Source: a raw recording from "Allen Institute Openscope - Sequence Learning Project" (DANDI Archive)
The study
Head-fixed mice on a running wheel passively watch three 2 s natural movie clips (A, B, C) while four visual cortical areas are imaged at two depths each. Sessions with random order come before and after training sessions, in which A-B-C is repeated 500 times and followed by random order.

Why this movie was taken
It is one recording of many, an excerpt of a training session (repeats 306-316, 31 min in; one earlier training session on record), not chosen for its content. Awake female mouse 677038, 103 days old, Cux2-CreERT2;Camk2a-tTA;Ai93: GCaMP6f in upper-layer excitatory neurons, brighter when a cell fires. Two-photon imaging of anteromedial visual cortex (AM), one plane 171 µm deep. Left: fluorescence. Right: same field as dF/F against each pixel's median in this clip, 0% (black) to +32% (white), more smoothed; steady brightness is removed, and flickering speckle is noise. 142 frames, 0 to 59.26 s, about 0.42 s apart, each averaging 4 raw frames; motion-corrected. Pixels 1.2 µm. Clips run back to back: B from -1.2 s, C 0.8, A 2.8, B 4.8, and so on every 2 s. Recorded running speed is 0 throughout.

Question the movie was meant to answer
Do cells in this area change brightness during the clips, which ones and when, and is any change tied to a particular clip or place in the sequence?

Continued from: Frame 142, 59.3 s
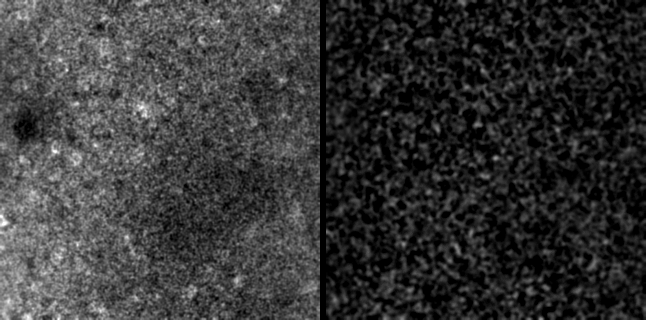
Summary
Upper-layer pyramidal neurons in AM receive visual and other cortical and thalamic input. When they spike, calcium enters and brightens GCaMP6f, which fades as calcium is cleared. Here firing was sparse: in nearly half the frames no source stood out, and usually one to three did otherwise.

The plane began silent (0.0 s). Single cells then fired in turn, including an upper cell at 5.5 s and a lower-edge ring cell at 3.4 and 6.3 s. The densest burst, at 14.3-16.0 s, involved several cells; two of them fired again at 18.1 s with new partners. Smaller groups appeared at 31.5-31.9 and 52.5 s. One right-edge neuron stayed bright from 34.9 s until it faded near 42.4 s. Many cells returned: the right-hand burst neuron and the ring cell at 33.2-34.9 s, the ring cell again at 45.8 s, the upper cell at 56.3 s. The last clear event was one soma at 58.8 s. The field as a whole brightened early in clips and dimmed late.

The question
The movie answers this partly. Individual cells clearly change brightness, by up to about 50%. A tie to clip or sequence position is not shown. The upper cell fired in B (5.5 s), A (21.0 s) and C (56.3 s); the centre-right cell in B (18.1 s), C (32.4 s) and A (52.5 s); the ring cell in three of ten As and one B. The best candidates are a small upper-left source lit 0.6-1.0 s into the first three As (3.4-3.8, 9.7, 15.6 s) but none of the next seven, and an upper ring soma lit 0.7-1.1 s into two successive Cs (31.5, 37.8 s). The first repeats more than shuffled timing predicts, but it was picked out after testing about 70 sources. Ten repeats would miss some cells that respond on a third of trials.

The field's swings do follow the clips, but they are nearly equal in dim and bright regions. The same clip-by-clip pattern appears in this mouse's other recordings, including one with random clip order, and is weaker or missing in other mice. Screen light reaching the detector is therefore likelier than neuropil firing.

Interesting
1. One neuron stayed bright for about 7 s (34.9-42.4 s), longer than an A-B-C cycle. After a plateau it faded smoothly with a time constant near 2.7 s, while most cells lost about two thirds of their signal in one 0.42 s frame. This could be persistent firing that tapers off, an internal-state signal or abnormal calcium handling. I am sure of the duration, unsure of the cause. Whole-session traces compared with pupil and face video, plus targeted electrical recording, would test it.

2. Scattered cells became active together, with partly overlapping members: the middle-left and upper-left neurons joined both the 15.1 and 18.1 s groups, and one cell of the 18.1 s group joined that at 52.5 s. Only the 15.1 s burst clearly exceeds what independent firing would give. Shared input, arousal or eye movements could recruit changing subsets. I am fairly sure of that burst, unsure of the smaller groups. No sideways shift accompanied them, but pupil and eye position and a calcium-independent reference label would test state and focus.

3. An oblique process, probably the right-hand neuron's dendrite, lit up with its soma at 14.3-15.1 s. By 15.6 s its outer part was gone and its inner part halved, while the soma kept over 80%. When the same soma was as bright again at 34.5 s, the process showed only weakly. Faster clearance in thin processes, with more membrane per volume, could explain the fade, and different burst patterns or a small focus change the weaker second showing. My confidence is low to moderate. Fast volumetric imaging of sparsely labelled cells would test it.

